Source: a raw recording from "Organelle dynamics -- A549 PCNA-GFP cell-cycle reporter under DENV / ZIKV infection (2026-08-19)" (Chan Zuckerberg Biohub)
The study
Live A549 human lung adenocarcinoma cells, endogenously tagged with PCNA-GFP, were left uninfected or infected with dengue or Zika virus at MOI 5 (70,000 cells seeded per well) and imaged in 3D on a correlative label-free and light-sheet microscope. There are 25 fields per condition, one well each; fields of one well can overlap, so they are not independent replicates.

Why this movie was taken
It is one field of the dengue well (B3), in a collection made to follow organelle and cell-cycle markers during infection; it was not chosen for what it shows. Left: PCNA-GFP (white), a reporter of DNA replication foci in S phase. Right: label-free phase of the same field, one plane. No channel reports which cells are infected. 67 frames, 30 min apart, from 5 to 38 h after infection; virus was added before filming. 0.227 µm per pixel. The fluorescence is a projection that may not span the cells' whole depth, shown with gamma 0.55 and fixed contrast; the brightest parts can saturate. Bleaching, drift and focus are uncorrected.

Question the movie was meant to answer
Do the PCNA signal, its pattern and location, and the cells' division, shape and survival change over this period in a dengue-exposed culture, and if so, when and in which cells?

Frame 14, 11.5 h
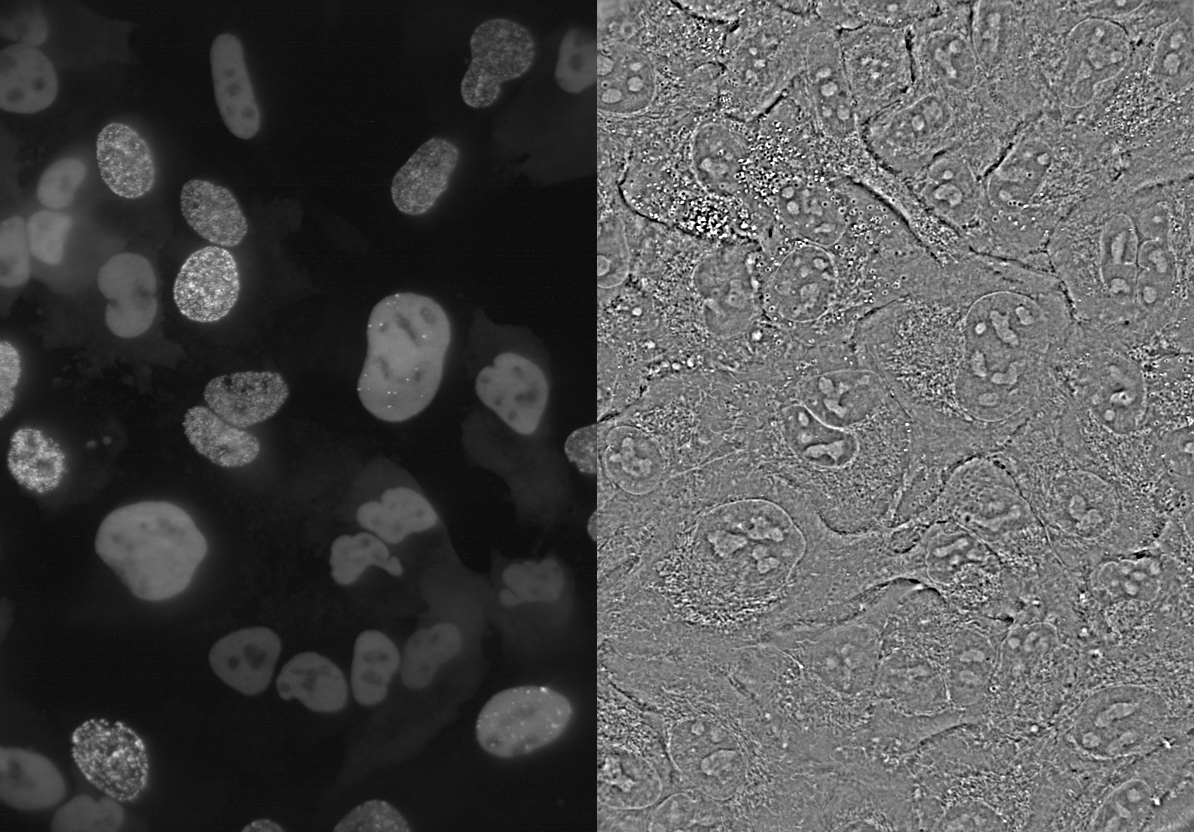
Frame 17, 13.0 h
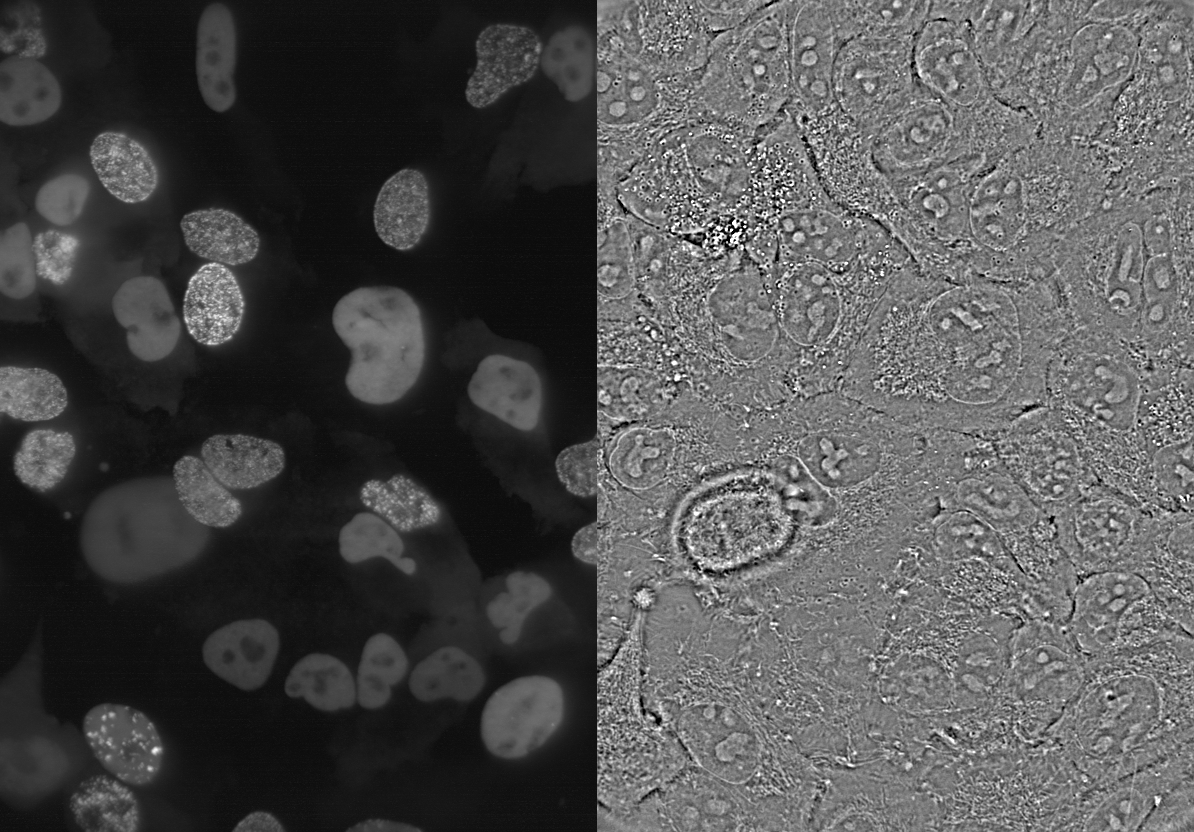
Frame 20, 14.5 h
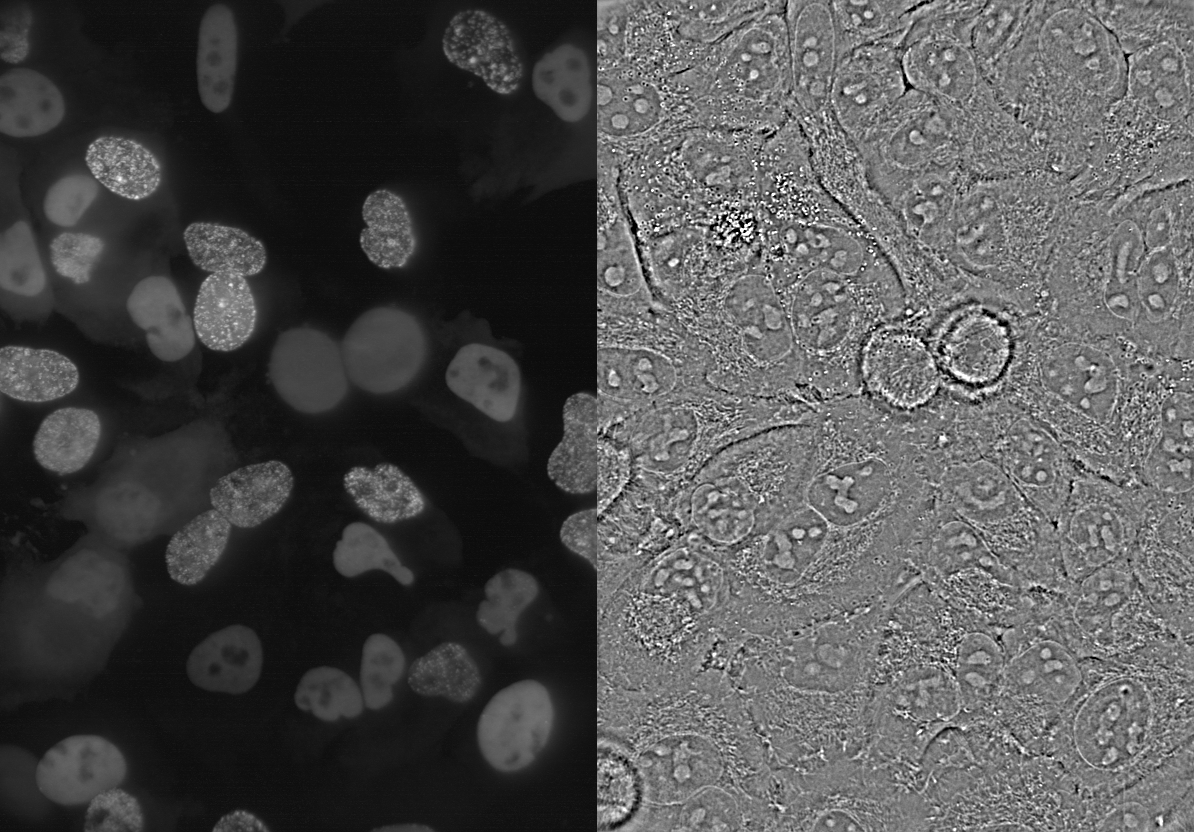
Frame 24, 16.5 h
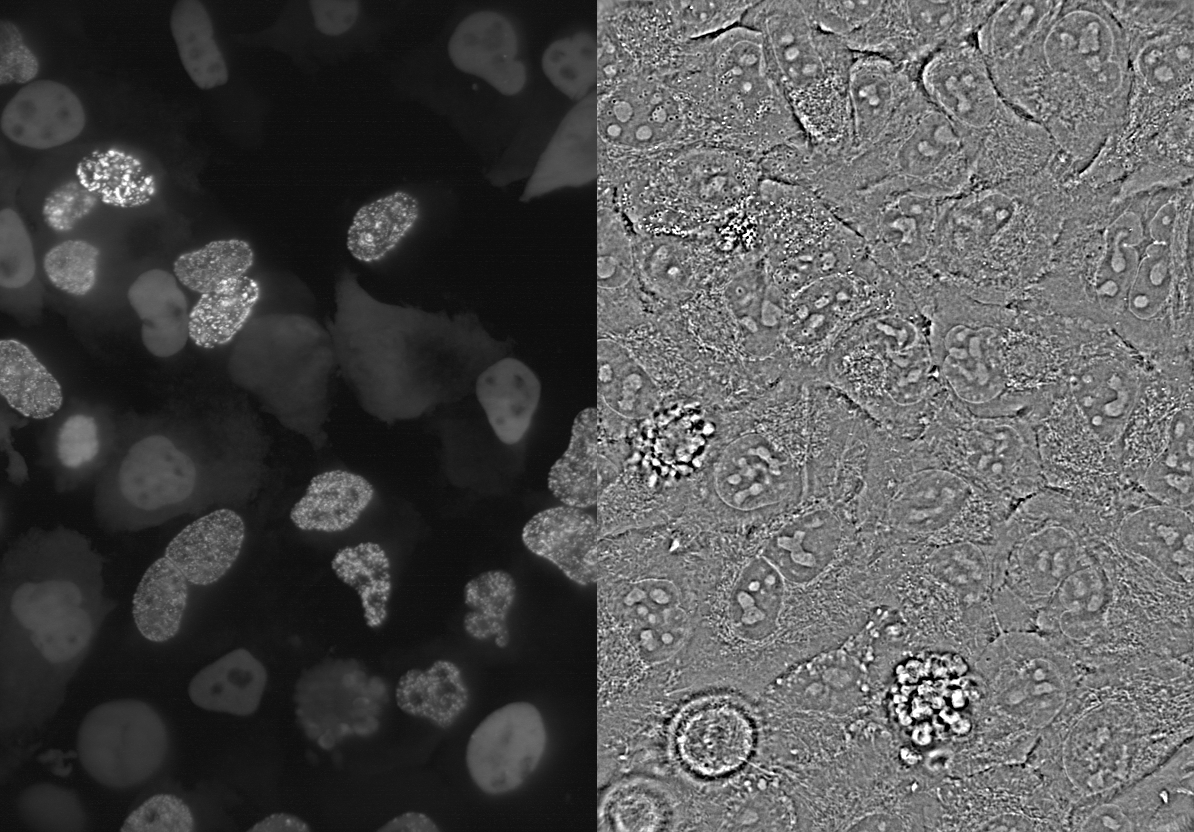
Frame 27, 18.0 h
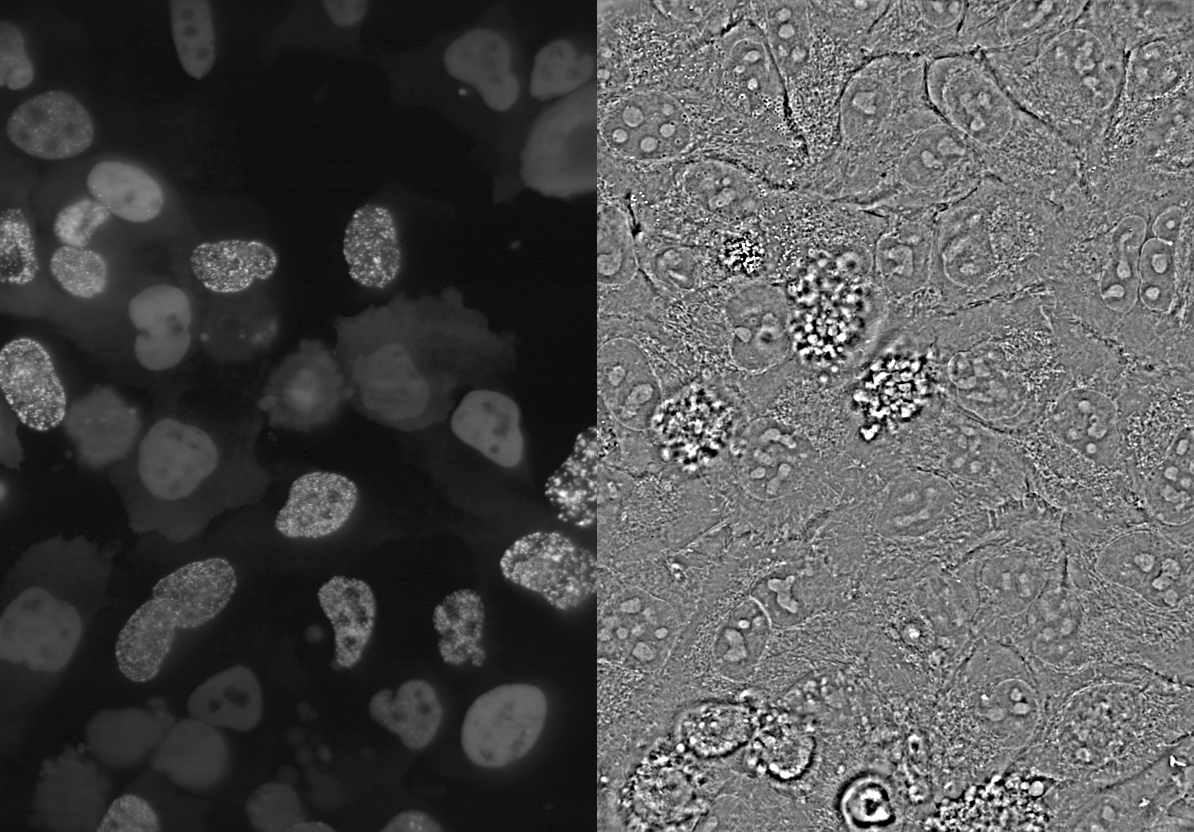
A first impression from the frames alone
Replication clamps disperse, reload and then the nucleus collapses within three hours. Seen: the nucleus is packed with coarse foci at 14.0 h, mostly diffuse with scattered spots at 14.5-15.0 h, regaining spots at 16.0 h, full of bright foci at 16.5 h, and two smooth bright bodies at 17.0 h. The touching partner keeps its foci throughout, which argues against a field-wide focus shift. Established: PCNA foci normally vanish when S ends, and PCNA can also be recruited to repair sites. Inference: this could be a reversible pause in replication, or a true S exit followed by massive repair-type loading just before death. Replication restarting over unrepaired damage might have triggered the death.

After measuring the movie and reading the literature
DNA-copying machinery switches off, restarts, then cell dies
One cell in a dengue-exposed culture let go of most of its DNA-copying clamps for about two hours, reloaded them and died within half an hour, but an uninfected cell did the same switch-off and reload and lived, so the pattern by itself does not signal infection or death.

What could not be tested comes first. There is no EdU, damage marker, p21 reporter or z stack, so cause and DNA synthesis itself are unmeasured, and most nuclei are not tracked through a whole S phase.

A cell copying its DNA carries many PCNA clamps on chromatin, seen as foci; at the end of S they let go. In one nucleus of this dengue-exposed field the foci index goes 0.37, 0.23, 0.13, 0.12, 0.21, 0.37 between 14.0 and 16.5 h, and at 17.0 h the cell is blebbing with two smooth nuclear bodies. The reader saw this correctly. The touching partner and the field's other replicating nuclei do not change. The target's foci pattern matches itself in each next frame better than any of 24-29 other nuclei, in 5 of 5 steps, so it is one nucleus throughout. The archive's projection may not span the nucleus and favours bright foci, so intensity is not PCNA amount; loss of foci from the projected depth is unlikely, since small sharp foci and nucleoli stay visible, but only the stack can exclude it.

Four nuclei in six movies show dispersal with reload: the target, two in another dengue field and one of the uninfected. The uninfected one was followed from S onset to exit. Its foci disperse from 0.29 to 0.11, return coarse at 0.36-0.39, then vanish normally to 0.05, and the nucleus is intact at the end. So in 1 of 4 the dispersal demonstrably lies inside S and needs neither dengue nor death. The other three are less certain: one dips to 0.07, like a finished S phase, one is shallow, and the target died 0.5 h after reload.

Some measurements go against reading the target as an interruption. Its index before dispersal is ordinary, as 23 of 90 exits peak no higher, and its incomplete dispersal is uncommon but shared by 7 of 90 exits. I therefore favour a reversible interruption of S at 0.65 and leave S exit followed by repair loading at 0.2. The claim that restarting triggered death is not supported: death within half an hour of reload occurred in 1 of 4, in a well full of dying cells.

Nearest known: cells lacking Cdt2 show alternating PCNA foci and p21, interpreted as interrupted replication (PMC5364389); untreated cells slow DNA synthesis when ATR lowers CDK2 activity (PMC6436092). What is left as new is the visible clamp cycle in A549 without engineered p21, including one uninfected nucleus. The record reports no result. EdU pulses, a p21 reporter and raw stacks would test it.

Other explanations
1. S ended and PCNA was recruited to damage before or during apoptosis: about 0.2. For: reload begins 1 h before and is full 0.5 h before collapse; the target's pre-dispersal peak is compatible with an ordinary exit. Against: residual foci; an uninfected nucleus reloads and lives. Not excluded.
2. Normal dip between early and late S: about 0.1, partly overlapping the best explanation. For: the control event lies between dense and coarse patterns. Against: few nuclei were detected doing so, but only 16 S runs of at least 6 h had both ends inside a track, so how common it is was not measured.
3. Foci left the projected depth: about 0.05. Against: partner and field unchanged, nucleoli in focus, small sharp foci remain. Needs the z stack.
4. Exchange of two nuclei: under 0.01.
5. Dengue-specific block: about 0.05 as a specific cause. Against: 1 of 4 events is uninfected; but infected cells are unlabelled and rates were not compared.
6. Light damage as the trigger: cannot be separated, all wells were illuminated.

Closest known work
Nearest, PMC5364389 (Barr 2017, passages opened): after Cdt2 depletion in RPE1, mRuby-PCNA foci and p21-GFP alternate, 'suggestive of interrupted cycles of incomplete DNA replication', with some cell death. The text places this in Supplementary Fig. 6d and Movie 5, not viewed. Same: PCNA foci lost and regained within S. Differs: engineered p21 stabilisation. Left as new: the sequence in four A549 nuclei without that treatment, one of them uninfected.
PMC6436092 (Daigh 2018, passages opened): endogenous replication stress causes ATR-triggered CDK2 dips and matching falls in global DNA synthesis in unperturbed MCF10A. Same: spontaneous transient slowing. Differs: no PCNA unloading or death in the passages read.
PMC3447815 (PCNA chromobody, passages opened): PCNA patterns through S; low hydroxyurea keeps small foci; no dispersal and reload in the passages read.
PMC9093132 (abstract only): Zika, DNA damage with unscheduled mitosis in neural progenitors; a different event.
PMC8600031 (abstract only): PARG inhibition, S arrest and apoptosis; not this live sequence.

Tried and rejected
Reload screen (579 tracks of at least 5 frames, six movies): 8 candidates, 4 rejected by eye as S-onset flash followed by normal fine early-S texture (DENV119 f28, DENV134 f20, CTRL77 f31 and f37). A second, relative-dip rule found no further clear case. Tracks break often: only 33 of 90 exits were followed for 8 frames and 16 S runs had both ends tracked, so reloads were missed and no rate or infected-versus-uninfected comparison is given. Track ends in S as a death count were rejected as mostly tracking losses. Foci correlation across the pause (target 0.34, control 0.37) does not tell restart of old foci from new late-S foci. My earlier argument that the target lacked a late-S peak is withdrawn: its peak is within the range of ordinary exits.

